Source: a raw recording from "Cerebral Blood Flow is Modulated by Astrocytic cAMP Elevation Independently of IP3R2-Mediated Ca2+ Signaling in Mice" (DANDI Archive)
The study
The authors ask whether a rise in astrocyte cAMP changes brain vessel diameter, and whether that needs calcium release through the IP3 receptor type 2 (IP3R2). They use a light-driven cAMP-making enzyme (bPAC) in mouse cortical astrocytes, with IP3R2 knockouts and startle or whisker stimulation as comparisons.

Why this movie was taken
It is one of several startle sessions in wild-type and knockout mice, not chosen for what it shows. This is an IP3R2 wild-type male, 20 weeks; a blue-light bPAC recording under the same subject id exists, but no light pulse is listed here. Somatosensory cortex is seen from above by one-photon macroscope. Left: red astrocyte calcium indicator, brighter when calcium rises; vessels are dark and single cells are not resolved. Right: smoothed change from the first 30 s, -5% (black) to +5% (white), mid-grey none, slow trend removed per pixel. Ten raw frames (5 Hz) are averaged, about 2 s per frame, 0 to 370 s. Startle times are not stored and scale is not recorded. Motion is uncorrected; blood volume, movement and bleaching also alter brightness.

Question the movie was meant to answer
Does the astrocyte calcium signal change during a startle session in a wild-type mouse and, if so, when and where?

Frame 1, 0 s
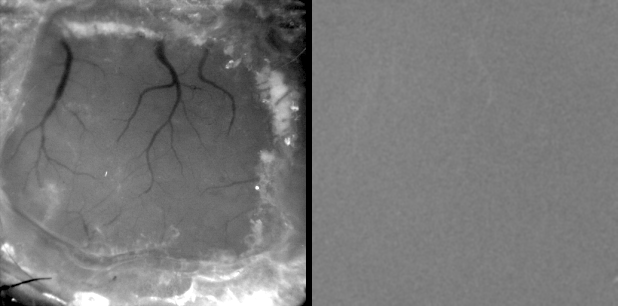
Astrocytes tile this patch of somatosensory cortex, their fine processes contacting synapses and their endfeet wrapping the vessels that supply the tissue. The red indicator reports their pooled cytosolic calcium as a diffuse glow, while pial vessels stand out dark because blood absorbs light and the vessels hide the labelled tissue beneath; several thick trunks enter from one edge of the window and taper into finer branches.

In other work, startle drives locus coeruleus neurons to release noradrenaline widely across cortex. Astrocytic alpha-1 receptors then act through Gq and IP3 to open IP3R2 channels on the endoplasmic reticulum, raising calcium over seconds in many cells together. This wild-type mouse keeps that release route, so the session asks whether arousal engages it, and whether the response is cortex-wide or local. Noradrenaline can also raise astrocyte cAMP through beta receptors, the signal bPAC is meant to mimic, but nothing here reports cAMP.

The astrocyte population now sits close to its reference level: the change map is almost evenly mid-grey, with no patch or wave of raised calcium. The faint pale lines along the central vessel tree more likely reflect small shifts in vessel position or calibre than endfoot calcium.

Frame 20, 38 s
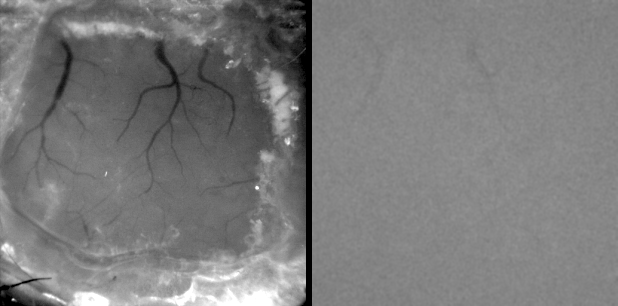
The astrocyte population stays near its baseline through 36 s, then the cortex brightens by about 0.45% in one 2 s step at 38 s. The bone and tissue around it gain only about 0.3%, so the cortex pulls slightly ahead; scattered light may carry part of a cortical signal outward, but a general change in light or detection could add to both. A startle acting through noradrenaline and IP3R2 could begin like this, and so could a brief fall in cortical blood volume, which would let more fluorescence out. One frame cannot separate them, so this is a first candidate that needs to last for seconds.

The larger pial vessels vary too. The side trunk is faintly pale at 12 s and dark by 20 s, and at 38 s it and the central trunk darken together as the tissue brightens. The field holds its position meanwhile, so more light-absorbing blood in the trunks, or less oxygen in that blood, is a likelier cause than movement. Dark trunks beside brighter tissue are not endfoot calcium; they suggest that blood and tissue signal change together.

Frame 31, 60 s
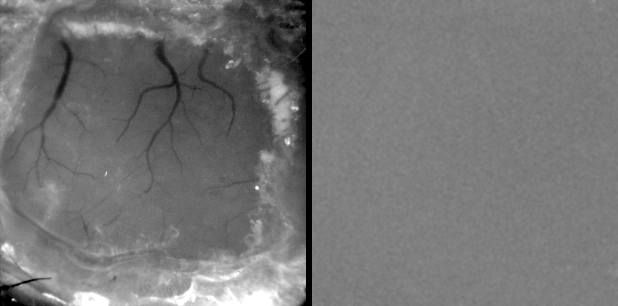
The cortex holds most of the rise that began at 38 s. It dips at 40 s, then averages nearly 0.5% above its earlier level from 42 to 50 s before dropping at 52 s and settling near reference by 60 s. The bone and tissue around it follow at about two-thirds of that size, so the cortex stays slightly ahead for some 12 s. That duration suits astrocyte calcium released through IP3R2 after noradrenaline, but it suits a passing fall in cortical blood volume as well. In other work, calcium-insensitive GFP in cortical neurons brightens by about 1% at locomotion onset (PMC12119086), so a change this small cannot be credited to calcium alone.

The dark trunks have almost cleared by 42 s, then waver: the side trunk is faintly pale at 50 s, both are faintly dark at 52 s, and the central trunk is pale at 58 s. A second tree, nearly invisible in the fluorescence and entering from the opposite side of the window, is very slightly paler than its surroundings from 38 to 50 s. It probably carries arterial branches; slight constriction would pale it, though rising calcium in the endfeet around them could too.

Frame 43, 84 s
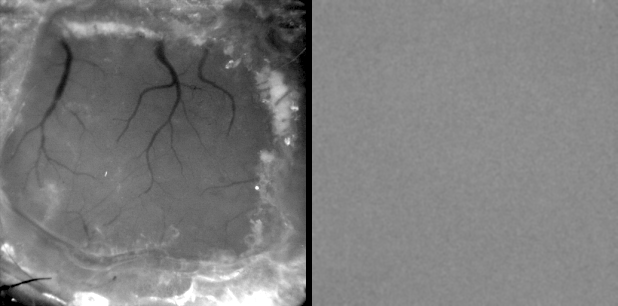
The astrocytes show no distinct calcium response here. The cortex and its surroundings sink together by about 0.3% at 74 to 76 s, then pale from 80 s to 84 s. The bone and tissue around the window brighten first, at 80 to 82 s, and the cortex catches up only at 84 s. IP3R2-dependent release should instead pull the cortex ahead, as it was from 38 to 50 s, so a change in light or detection, with a little extra blood holding the cortex back, reads better. Only a continued rise led by the cortex would make this a candidate.

The pial trunks flicker. The side trunk is faintly pale at 64 s and again at 72 s, and at 82 s it and the central trunk pale together before returning to mid-grey at 84 s. The probable arterial tree is faintly dark at that same moment, which fits slight dilation there with less blood in the trunks. These changes last a frame or two, and the neighbouring tissue gives no local signal that would point to endfoot calcium.

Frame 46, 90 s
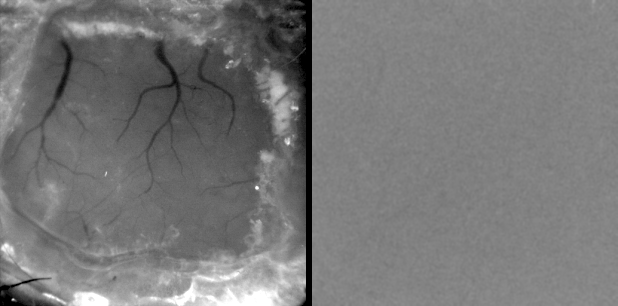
The astrocytes do not follow the paling at 84 s with a calcium response. The map falls back toward mid-grey by 86 s and is close to reference at 90 s, with the cortex losing about 0.4% and its surroundings about 0.25%. IP3R2-dependent release across many cells would be expected to build over seconds and hold the cortex above the bone, so this reversal rules out the brightening as a candidate startle response. A change in light or detection, with slightly more blood in the cortex, fits better.

The central pial trunk darkens faintly at 86 to 88 s and the side trunk follows at 88 s; both have almost vanished from the map by 90 s. A brief, small increase in blood volume could do this. The neighbouring tissue shows no matching local signal, so nothing links the vessel change to astrocyte calcium.

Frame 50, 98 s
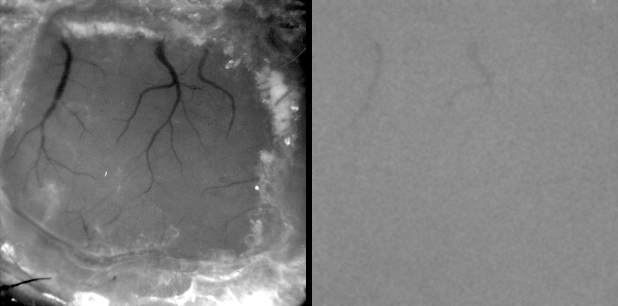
The cortex steps up again at 98 s, by about 0.4% in 2 s, moving ahead of the surrounding bone after lagging slightly behind it from 90 to 96 s. This comes 60 s after the similar step at 38 s. Other startle sessions of this study, in wild-type and knockout mice alike, step up on the same 60 s schedule, so a timed startle stimulus is the likeliest trigger, although its times are not stored. Astrocyte calcium rising through IP3R2 would brighten the cortex, but so would less blood in the tissue, and the knockouts show that IP3R2 release is not required for a step of this kind.

The pial vessels respond at the same moment: the side trunk and the central trunk, with one of its branches, darken together after being nearly invisible from 92 to 96 s, as they did at 38 s. An even change in illumination would alter vessels and tissue by the same fraction, so it cannot explain these traces, and the field does not shift. More blood in the trunks, or less oxygen in it, is the better reading. The dark trunks could be veins, filling passively, as much as dilating arteries.

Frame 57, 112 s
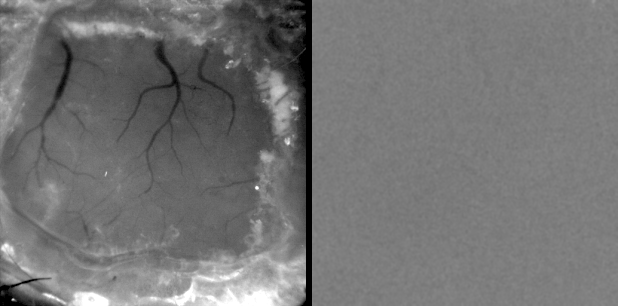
The cortex stays bright for about 12 s after the step at 98 s, then falls back. It dips at 100 s, averages about 0.35% above its earlier level from 102 to 110 s, and drops by about 0.7% at 112 s. The surrounding bone follows at some two-thirds of that size, so the cortex is slightly ahead at 104 and 110 s. This repeats the course seen from 38 to 50 s: a step, a dip 2 s later, and a plateau of several seconds. A startle response is therefore likely, but the plateau could come from astrocyte calcium or from reduced blood volume in the tissue.

The pial vessels are darkest at 100 s, when a third trunk joins the central and side trunks. All three clear by 102 s, then darken faintly again at 104 to 106 s. The darkening lies inside the vessels without paired pale and dark edges, and the bone keeps its sharpness, so a sideways or focus shift explains it poorly. A pulse of blood arriving in, or held back in, the trunks as the mouse startles would explain both the dark vessels and the tissue dip at 100 s, since the added blood would hide tissue fluorescence.

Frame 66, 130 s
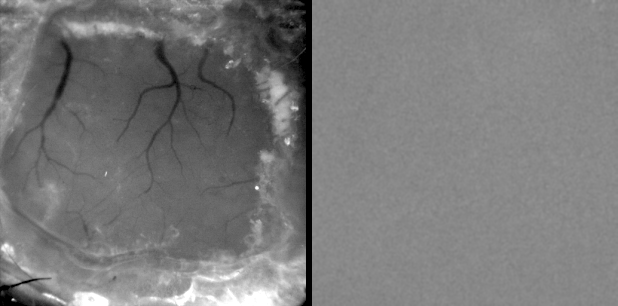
The astrocyte population gives no new calcium response from 112 to 130 s. The map flickers within about half a percent and ends slightly paler than at 112 s, but bone and cortex pale together and no patch stands out. IP3R2-dependent release would have to lift the cortex above its surroundings, so only a continued rise led by the cortex would make this a candidate.

The pial trunks reverse the darkening seen at 98 to 100 s. All three are faintly pale at 114 s and again at 118 s, and the traces have gone by 124 s. Less blood absorbing light would do this, so the trunks probably hold slightly less blood, or better-oxygenated blood, once the response has passed. The neighbouring tissue stays flat, so the pale lines do not indicate endfoot calcium.

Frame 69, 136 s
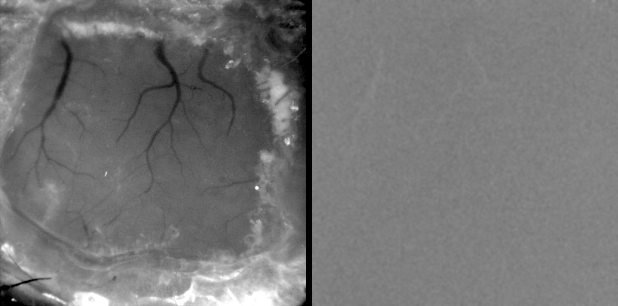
The astrocyte population does not build on the slight paling at 130 s. The map drops back by about a third of a percent at 132 s and stays there to 136 s, with bone and cortex moving together, so that paling is no longer a candidate calcium response and no IP3R2-dependent rise has appeared.

The pial vessels reverse again: faint dark traces along the central and side trunks at 132 s are gone by 134 s, and by 136 s the side trunk, the central trunk and one of its branches are faintly pale. A small fall in blood content after a small increase would give this sequence. A full reversal within about 4 s is fast for vasomotion, which in other work usually cycles near 0.1 Hz, but passive filling and emptying of veins need not follow that rhythm. The tissue beside these vessels stays flat, so the pale lines again give no evidence of endfoot calcium.

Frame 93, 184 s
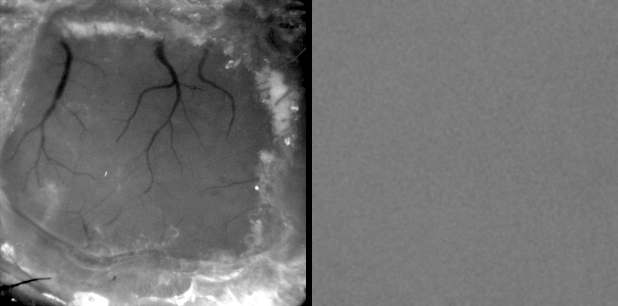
The cortex answers a third time at 158 s, again 60 s after the previous step. It first sinks with its surroundings to about 0.4% below reference at 142 to 144 s, a shared drift in light or detection. At 158 s it steps up by about a third of a percent, dips at 160 s, and then stays about a third of a percent above its earlier level from 162 to 170 s, leading the bone by about 0.1% until it fades by 174 to 178 s. Startle-driven astrocyte calcium has this time course, but so would a passing fall in cortical blood volume, and knockout sessions step up at the same time.

The pial vessels take part: the side, central and third trunks all darken faintly at 158 s, remain so at 160 s, and clear by 162 s. The darkening is weaker than at 98 to 100 s, so the vascular part of the response varies from one occasion to the next. The trunks are almost invisible on the map by 184 s, and blood content is probably close to its reference again.

Halfway through, three small cortical brightenings on a 60 s schedule are the only repeated response. A very slow calcium change would be removed with the trend.

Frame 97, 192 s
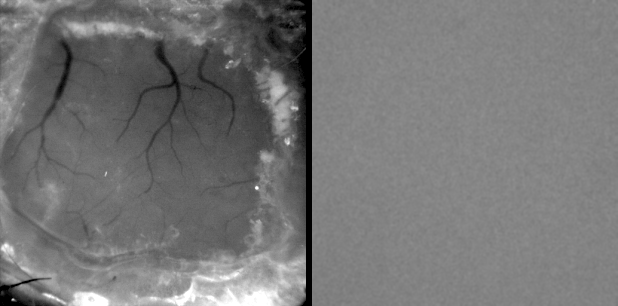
The astrocyte population shows no calcium event between 184 and 192 s. The map alternates slightly darker and lighter from one 2 s frame to the next, then ends a little paler at 192 s after a single step of roughly half a percent. Bone and cortex pale together, and no patch or vessel border stands out. Noradrenaline acting through IP3R2 would be expected to lift the cortex above its surroundings and hold it there for seconds, so this last step again fits illumination or detection flicker unless it keeps building within the cortex.

The pial trunks stay almost invisible on the map throughout, so blood volume and brain position are probably steady. That makes this a quieter stretch than 98 to 136 s, and it gives no hint of a startle-related movement or dilation, although a startle that left both vessels and calcium unchanged cannot be excluded.

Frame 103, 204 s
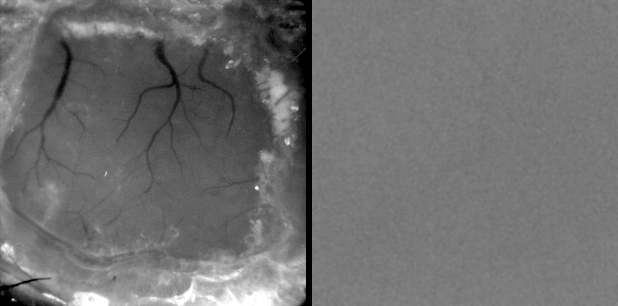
The astrocyte population does not build on the paling at 192 s, so that step drops out as a candidate calcium response. The map falls by 196 s, recovers at 198 s, then slips to slightly below reference at 204 s. These swings of roughly half a percent span cortex and bone together. Noradrenaline-driven release through IP3R2 should instead hold the cortex above its surroundings for seconds.

The pial vessels stir weakly again. The central trunk darkens faintly at 194 s, the side trunk is barely pale at 196 s, and faint dark traces appear along both at 200 s; only a trace on the central trunk remains at 204 s. Small, passing changes in blood volume or oxygenation are the simplest cause, since the field does not shift with them. The neighbouring tissue shows no matching signal, leaving no evidence for endfoot calcium or a startle response.

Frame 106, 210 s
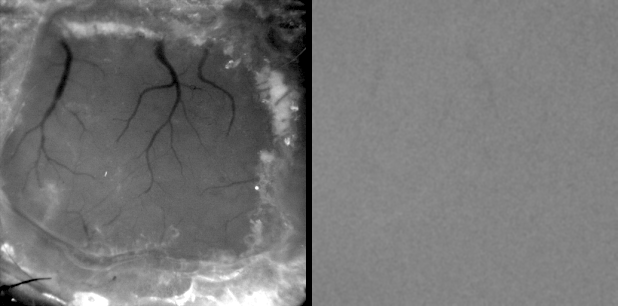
The astrocyte population shows a paling that builds over several frames instead of flipping back: the map climbs from slightly below reference at 204 s through 206 and 208 s to slightly above it at 210 s. Rising over seconds is a time course expected of noradrenaline-driven IP3R2 release, but the total is only just under half a percent. The bone and tissue around the window gain most of that too, and the cortex leads by no more than a few hundredths of a percent at the end. It also falls between the 60 s steps that have marked the earlier responses, so it is a weak candidate.

The central pial trunk is faintly pale at 206 s and almost invisible at 208 s, then both it and the side trunk are faintly dark at 210 s. Slightly more blood absorbing light would fit the last of these. The traces do not show endfoot calcium.

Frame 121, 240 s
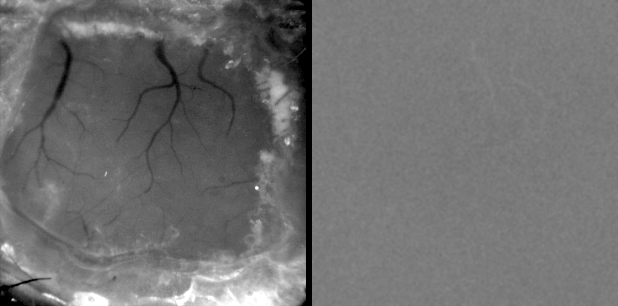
The cortex brightens a fourth time at 218 s, on the same 60 s schedule. It steps up by about 0.6% in 2 s, loses nearly all of it at 220 s, then recovers to about 0.5% above reference by 224 s and holds there to 228 s before falling at 230 s. The cortex leads the bone by about 0.1 to 0.2% from 222 to 228 s. A startle is therefore the likely trigger. The plateau could be astrocyte calcium, but reduced blood volume in the tissue would look alike.

The pial vessels explain the dip: the side trunk, central trunk and one of its branches are dark at 220 s, exactly when the tissue loses its brightness, and invisible by 222 to 224 s. A short pulse of blood through cortex and trunks would hide tissue fluorescence and darken the vessels together; the field neither shifts nor loses focus. From 232 s the central trunk turns pale, joined by the side and third trunks at 234 s, and at 240 s the central and third trunks are still pale while the side trunk is not. Less blood in the trunks after the response would fit, with each trunk recovering on its own course.

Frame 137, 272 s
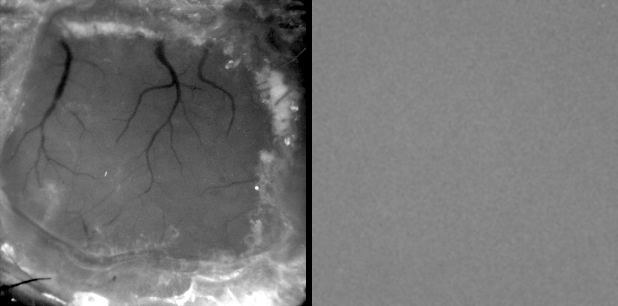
The astrocyte population shows no calcium rise in this stretch. The cortex instead sinks below its surroundings at 246 to 248 s, by about 0.15%, the reverse of what calcium release would give, and recovers by 250 s. The probable arterial tree darkens against its neighbouring tissue as this happens, most clearly at 248 s, so the arteries probably dilate a little and the added blood absorbs more of the cortical fluorescence. A smaller dip at 262 s goes with the same darkening. The map then wavers by up to half a percent and is slightly paler than reference at 272 s, without a sustained lead by the cortex.

The central and third pial trunks stay faintly pale to about 250 s, joined by the side trunk at 242 and 248 s, then fade. That is longer than the earlier quick reversals and fits a small, lasting fall in their blood content. Their pale phase overlaps the arterial darkening, so the two sets of vessels are moving in opposite directions. Faint dark traces at 254 s, and again at 266 to 268 s, are gone by 272 s.

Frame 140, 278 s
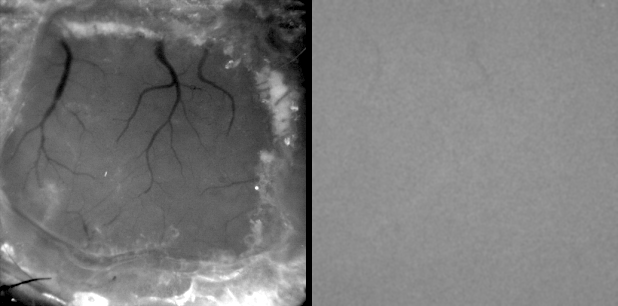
The cortex gives its sharpest brightening so far, stepping up by about 0.7% in 2 s at 278 s after staying near reference through 276 s. Surrounding bone gains about 0.5%, and the central cortex leads the margins by about 0.2%. The step falls 60 s after the one at 218 s and belongs to the series at 38, 98, 158 and 218 s, so a timed startle is the likely trigger. Noradrenaline acting through IP3R2 could raise calcium in many astrocytes together, but the knockout sessions step up on the same schedule, so a fast, IP3R2-independent cause, such as less blood in the tissue, must be at least part of it.

The side and central pial trunks, invisible until 276 s, appear as faint dark traces at the same time, as they did at 38, 98 and 158 s. They may hold more light-absorbing blood, or simply brighten less than the labelled tissue around them. The probable arterial tree pales slightly meanwhile, which fits brief constriction. A rise that continues for several seconds and stays strongest in cortex would suit astrocyte calcium better than a quick return.

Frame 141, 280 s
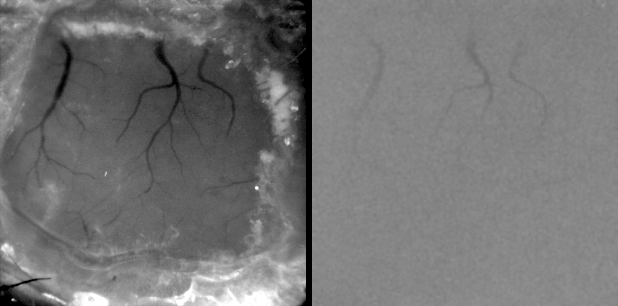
The cortex loses most of its brightness at 280 s. It falls by about 0.5%, the margins by about half as much, so the cortex drops from leading the bone to lying just below it. The same dip followed the earlier steps by 2 s. An IP3R2-dependent rise should not collapse in 2 s, but blood spreading through the tissue could hide it for a moment.

The pial vessels show that blood: the central trunk darkens along with its branches, the third trunk appears along its length, and the side trunk deepens. Since the darkening grows as the tissue falls back, it is not merely vessels brightening less than the tissue. The traces lie inside the vessels without a paired pale edge, the field does not shift, and the bone stays as sharp as before, which favours more light-absorbing or less oxygenated blood over movement. If these trunks are veins they could fill passively, for example as a startle raises venous pressure; if arteries, they would have to dilate within 2 s. Delayed calcium remains possible.

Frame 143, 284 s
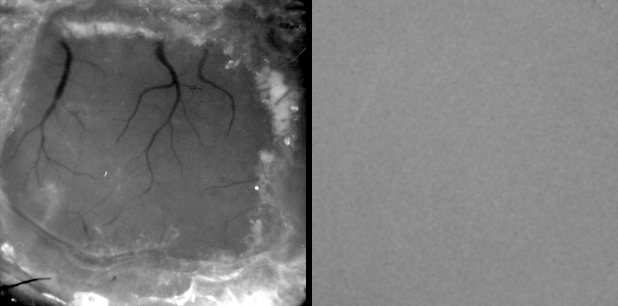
The cortex brightens again over 282 and 284 s, to about 0.6% above reference, as the vessels clear. The margins pale too, by about 0.5%, so the lead of the cortex is small. This is the same recovery that followed the dips at 40, 100 and 220 s, and it suits a slower response that was hidden while extra blood lay over the tissue. Noradrenaline acting through IP3R2 could produce that slower part, as could a lasting fall in tissue blood volume.

The pial vessels do not hold the darkening seen at 280 s. All three trunks and the central branches vanish from the map within one 2 s step, with a faintly pale trace on the central trunk at 282 s and on both it and the side trunk at 284 s. Smooth muscle usually takes several seconds to relax and re-contract, so this speed argues against active dilation of arteries and suits a passive pulse of blood through veins.

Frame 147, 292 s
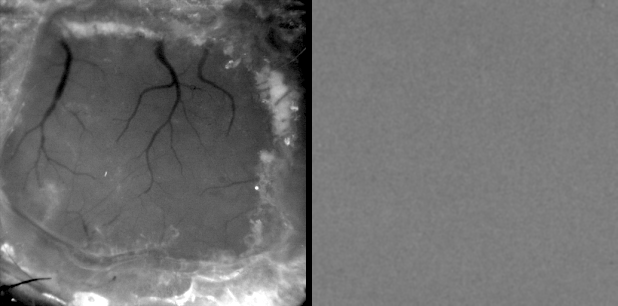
The cortex holds its second brightening to 290 s and loses it at 292 s. From 282 s it eases from about 0.6% down to 0.3% above reference, then drops by about 0.4% in one 2 s step. The whole response has lasted some 12 s, like those that began at 38, 98 and 218 s. The margins nearly match the cortex this time, so shared light or scattered fluorescence makes up most of the plateau, and a calcium contribution cannot be separated from it.

The pial vessels briefly reverse the darkening of 280 s: after a barely dark trace at 286 s, the central trunk, its branches and, more weakly, the side trunk turn pale at 290 s and are nearly invisible by 292 s. Less blood, or better-oxygenated blood, in the trunks after the pulse would give this, and the field again does not shift. Pale trunks also followed the earlier darkenings, so a rebound of this kind seems part of the vascular response.

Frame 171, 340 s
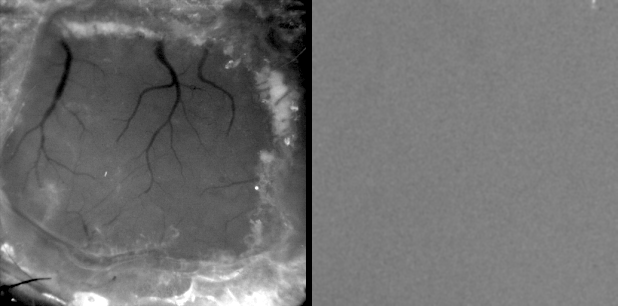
The cortex gives at most a weak response at 338 s, where a sixth step would be due. It stands about 0.2% above its preceding level for one frame and falls back at 340 s, and the bone matches it, so the cortex has no clear lead. Before that the map is slightly below reference from 298 to 322 s and drifts up by a few tenths of a percent to 332 s, with margins and cortex alike. Light or detection drift is the better reading for that climb. If the mouse startled at 338 s, its astrocytes and vessels responded less than at the five earlier times, as habituation might cause, though one weak response cannot show it.

The pial vessels are quiet. The central trunk is faintly pale at 300 s and clearly darker at 326 to 328 s, when the third trunk joins it but the side trunk does not; all have cleared by 330 s. This lies between the due times, so it is probably a spontaneous change in blood content. No trunk darkens clearly at 338 or 340 s.

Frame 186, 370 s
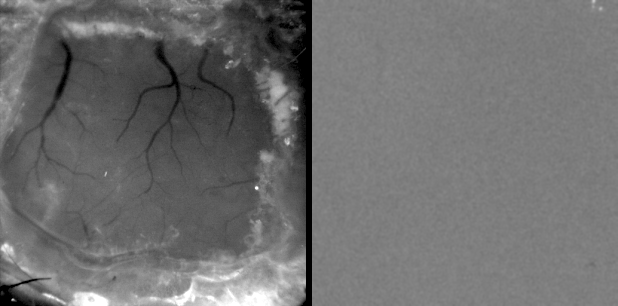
The cortex ends the session without another distinct response. The map alternates between about reference and 0.3% above it from 342 to 356 s, then settles near reference by 370 s, with bone and cortex moving together. The lead of the cortex never exceeds 0.1%, so this adds no evidence for calcium release.

The pial vessels change once more: the side and central trunks darken faintly at 358 s and clear by 360 s, and the side trunk darkens again at 366 s. Small changes in blood content would explain both.

Over the whole session, the cortex brightens by a few tenths of a percent for about 12 s at 38, 98, 158, 218 and 278 s, with a dip 2 s in as dark vessels appear or persist. The regular 60 s spacing points to startle. The response is not proof of IP3R2-dependent calcium: knockout sessions show it too, tissue blood changes with it, and pooled one-photon signal can hide sparse or endfoot events.

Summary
Astrocytes tile this somatosensory cortex and wrap its vessels with endfeet. In other work, startle-driven noradrenaline raises their calcium over seconds (PMC6981284). Here the cortex responds on a 60 s schedule, at 38, 98, 158, 218 and 278 s, and at most weakly at 338 s. Each time it steps up by about 0.3 to 0.7% within 2 s, dips 2 s later, then stays about 0.3 to 0.5% above its earlier level for several seconds and is back after about 14 s. The bone and tissue around the window show about two-thirds of the change. Other small swings are shared by bone and cortex, which fits light or detection drift.

The pial trunks darken around the dips at 98–100, 158–160, 220 and 278–280 s, and also at 38 s, then largely clear within 2–4 s. The field does not shift with them and the bone stays sharp, so a pulse of blood, or of less oxygenated blood, is likelier than movement. A second tree, probably arterial, pales slightly at the steps.

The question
Yes, the signal changes, weakly and repeatedly, across the whole cortex and most near its centre. The even 60 s spacing makes startle the likely trigger, although startle times are not stored; four other startle sessions, two wild-type and two knockout, follow the same schedule. Whether the change is astrocyte calcium is unresolved. The two knockouts show mean steps of about 0.5 and 0.6%, against 0.4% here, so the step does not need IP3R2. In other work, knockout astrocytes keep some residual calcium signals (PMC12293227), and calcium-insensitive GFP brightens by about 1% at locomotion onset (PMC12119086). Less blood in the tissue could therefore explain much of it. The plateau of several seconds is the best candidate for calcium, but it too appears in knockouts. A large pooled calcium rise is unlikely; a small, sparse or endfoot one is not excluded, and detrending removes slow changes.

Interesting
1. The step and the plateau are separated by a dip when the trunks are dark. A startle may briefly push blood into cortex and veins, hiding a steadier tissue signal. I am fairly confident of the timing, less of the cause. The unaveraged 5 Hz frames with a body camera and reflectance imaging would test it, since a 2 s average could hide a very brief twitch.

2. Two vessel trees behave oppositely. At 246–248 s the second tree darkens and the cortex falls below its margins while the trunks stay pale, as if arteries dilate there. The thick trunks are then probably veins. Confidence is low to moderate. In other work large draining veins lose haemoglobin at locomotion onset (PMC11931294), the opposite of this darkening, so startle may act differently, or oxygenation may matter. Flow direction, a smooth-muscle label and two-wavelength reflectance would settle it.

3. Knockouts share the response. It may be vascular, or calcium that enters without IP3R2. Confidence that IP3R2 is not required is moderate, from two knockout sessions. A calcium-insensitive red label in the same startle protocol would show how much blood alone contributes.

